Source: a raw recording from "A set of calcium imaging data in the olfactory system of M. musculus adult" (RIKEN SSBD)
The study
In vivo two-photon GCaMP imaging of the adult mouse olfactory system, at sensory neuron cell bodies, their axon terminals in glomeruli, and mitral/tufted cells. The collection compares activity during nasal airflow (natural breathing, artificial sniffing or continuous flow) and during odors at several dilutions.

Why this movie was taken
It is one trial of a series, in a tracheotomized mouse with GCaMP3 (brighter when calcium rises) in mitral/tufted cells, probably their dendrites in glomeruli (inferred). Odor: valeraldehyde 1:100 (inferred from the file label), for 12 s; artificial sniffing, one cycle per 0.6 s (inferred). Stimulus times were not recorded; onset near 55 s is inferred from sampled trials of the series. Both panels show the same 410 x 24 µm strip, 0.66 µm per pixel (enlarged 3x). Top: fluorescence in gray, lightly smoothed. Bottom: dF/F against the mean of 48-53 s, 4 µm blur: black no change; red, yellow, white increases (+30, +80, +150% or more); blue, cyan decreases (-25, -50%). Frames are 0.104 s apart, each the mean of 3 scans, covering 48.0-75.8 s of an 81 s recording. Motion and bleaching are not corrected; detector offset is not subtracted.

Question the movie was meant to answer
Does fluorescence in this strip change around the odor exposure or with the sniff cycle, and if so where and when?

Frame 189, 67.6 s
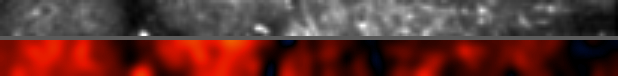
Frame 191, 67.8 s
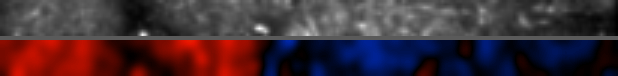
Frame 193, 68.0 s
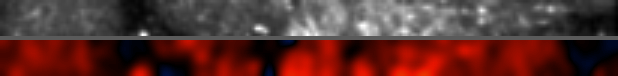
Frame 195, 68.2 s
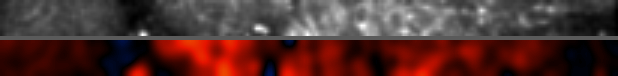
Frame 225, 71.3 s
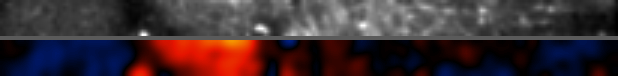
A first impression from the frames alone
After the offset collapse, sniff responses of the first glomerulus grow again, hold for about 2 s and only then fade. Seen: the signal collapses to about +25% by 67.6 s and +11% by 68.0 s. Its sniff crests then increase, about +22% at 68.2 s and +35% at 68.8 s, hold at +32-34% to 71.2 s, and fall to about +24% at 71.8 s and +13% at 74.2 s. Simple washout of residual odor should give crests that shrink steadily. Inference: recovery from adaptation or from odor-recruited inhibition while residual odor or airflow still drives the axons, or a temporary gain increase in the tufts. An uneven return of odorant from tubing or mucus is also possible.

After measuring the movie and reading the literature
After the odor, one silent sniff, then rebound
When a 12-second smell ended, one spot in a mouse's olfactory bulb showed no detectable response to the next artificial sniff and then responded again, at about a third of its earlier strength, before fading over several seconds, in 4 of 4 trials; whether the brain or the odor equipment causes this is untested.

What decides the cause could not be tested: there is no odor or airflow trace, no axon-terminal imaging, and no second animal, odor dose or blank trial. What follows is a secure pattern in one glomerulus with an open cause.

The first reader saw that, after valeraldehyde ends, the glomerulus beside the gap collapses, then its sniff responses grow again before fading. The pixels confirm this. In movie 13 the last odor-driven crest is at 66.9 s. The sniff due near 67.5 s gives no crest, which the reader missed. Crests then return at 44% and 73%, stay near 71% until 70.6 s, and fall to about 27% by 75 s.

The other three trials show the same order. With indicator decay removed, drive per sniff averages 149 for the last odor sniff, then -1, 33, 55, 53, 45 and 37. Sniff 1 is weakest and sniff 3 stronger than sniff 2 in 4 of 4 trials and in 44 of 48 patches of the glomerulus; none of 76 odor sniffs before offset was as weak. The exact zero depends on the assumed decay constant, but the order does not. Adding the second sniff's drive at the missing sniff would have shown. The 2 s plateau is not general: movie 14 fades earlier.

The display could not have made it. Frames average three scans, but they fall within about 0.05 s of each crest; changing the contrast floor rescales the values without altering the order. In-plane position is steady, and the rebound has the glomerulus's own odor-response pattern. A small focus-index rise at offset does not match the dip or the fade.

Steady washout alone is excluded, because the first sniff should then be the strongest. The late phase of the rebound suggests odor still drives it. Two accounts are nearly level. Delivery is slightly favored: one sniff of clean air, then dilute odor. At the second sniff the airflow-responsive regions jump too, in 12 of 12 region-trials, as a shared equipment event would give. Against it, the other strong responder, G0, shows no comparable regrowth, and the lag does not follow drive. The alternative is retained odor with brief neural suppression; release from inhibition could explain the shared jump.

Post-odor suppression and rebound in bulb glomeruli are known (PMC13066794). What may be new is one missing sniff followed by regrowth in the same odor-excited glomerulus. The source paper could not be read, so it may already plot this.

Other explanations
1. Retained odor with brief neural suppression (about 0.33): odor left in mucus or tubing still drives the axons while receptor-neuron adaptation or bulb inhibition hides the first sniff. For: late phase of the rebound; suppression limited to G1 while G2-G4 continue; release from inhibition could explain the G2-G4 rise. Against: no direct evidence of retained odor or of inhibition; the G2-G4 jump at sniff 2 in 12 of 12 is as easily a delivery event.

2. Rebound or gain increase without odor (about 0.15). For: airflow glomeruli stay raised for about 2 s. Against: G1's lag differs from its pre-odor airflow lag, and its crests are several times its pre-odor airflow response.

3. Imaging artefact (about 0.04). Against: steady in-plane position at rebound, display-floor and tau tests, injection control, matched spatial map. A small focus change is not fully excluded: the texture index of G2-G4 rises from 0.034 in late odor to 0.035-0.036 at sniff 1 and stays 0.035-0.038, with no step matching the dip or fade.

4. Simple washout alone: rejected; it predicts sniff 1 at least as large as sniff 2, seen in 0 of 4. The remaining probability (about 0.06) is for mixtures or causes not listed.

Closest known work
Nearest, PMC13066794 (opened by passages): mouse bulb glomeruli imaged with detector-verified odor timing. ON and OFF ensembles are nearly exclusive; it mentions suppression after offset and rebound of glomeruli suppressed during odor. Same: seconds-long post-odor dynamics. Left as new: the same strongly ON glomerulus is silent or nearly so for one sniff and then excited again; no sniff-by-sniff offset series in the passages read.

PMC3578271 (opened by passages): calcium OFF responses in juxtaglomerular neurons, timed to odor end. Differs: neighboring cells, not an ON glomerular tuft.

PMC8059884 (opened by passages): inhalation-linked glutamate input to mitral/tufted cells, including increases that return slowly after offset. Differs: no dip and regrowth in the passages read.

PMC6397952 (opened by passages): mitral/tufted cells coding concentration steps between sniffs, ON/OFF selective. Differs: spikes in single cells.

PMC3610170 (opened by passages): apparent offset responses can come from sniff changes. Here sniff timing is unchanged at offset.

PMC6597857 (opened; no match for offset or rebound). PMC4585128 and PMC5719977 (abstract openings only): habituation or adaptation to prolonged odor.

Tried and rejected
- In-plane motion, frame repeats, G1 saturation: no step at the rebound; G1 saturation below 0.1%.
- Averaging and sampling: frames fall within about 0.05 s of each crest, too close for the 3-scan mean to remove a whole sniff.
- Display floor: adding -0.02 to +0.10 scales the values but leaves the order.
- Scattered light from airflow glomeruli: they crest at sniff 1 while G1 does not; the rebound map matches G1's odor map, r = 0.84-0.94.
- Indicator decay hiding a normal sniff: tau variation and injection.
- Airflow interruption at offset: G2-G4 amplitudes normal at sniff 1.
- Focus: bright-spot peak was useless because it saturates in 3 of 4 movies; texture index shows a small rise at offset, no step at rebound.
- Lag as a test of retained versus returning odor: not decisive.
- My first tau fit for movie 12 failed (started on the wrong crest); a common 0.44 s was used.
- Counted against a clean claim: 4 of 48 sub-blocks lack the full order, 3 of them in movie 15.
- Changed after rechecking: delivery is now the leading account because of the shared jump at sniff 2.
- Ten literature searches gave neither the source paper nor an identical sequence.

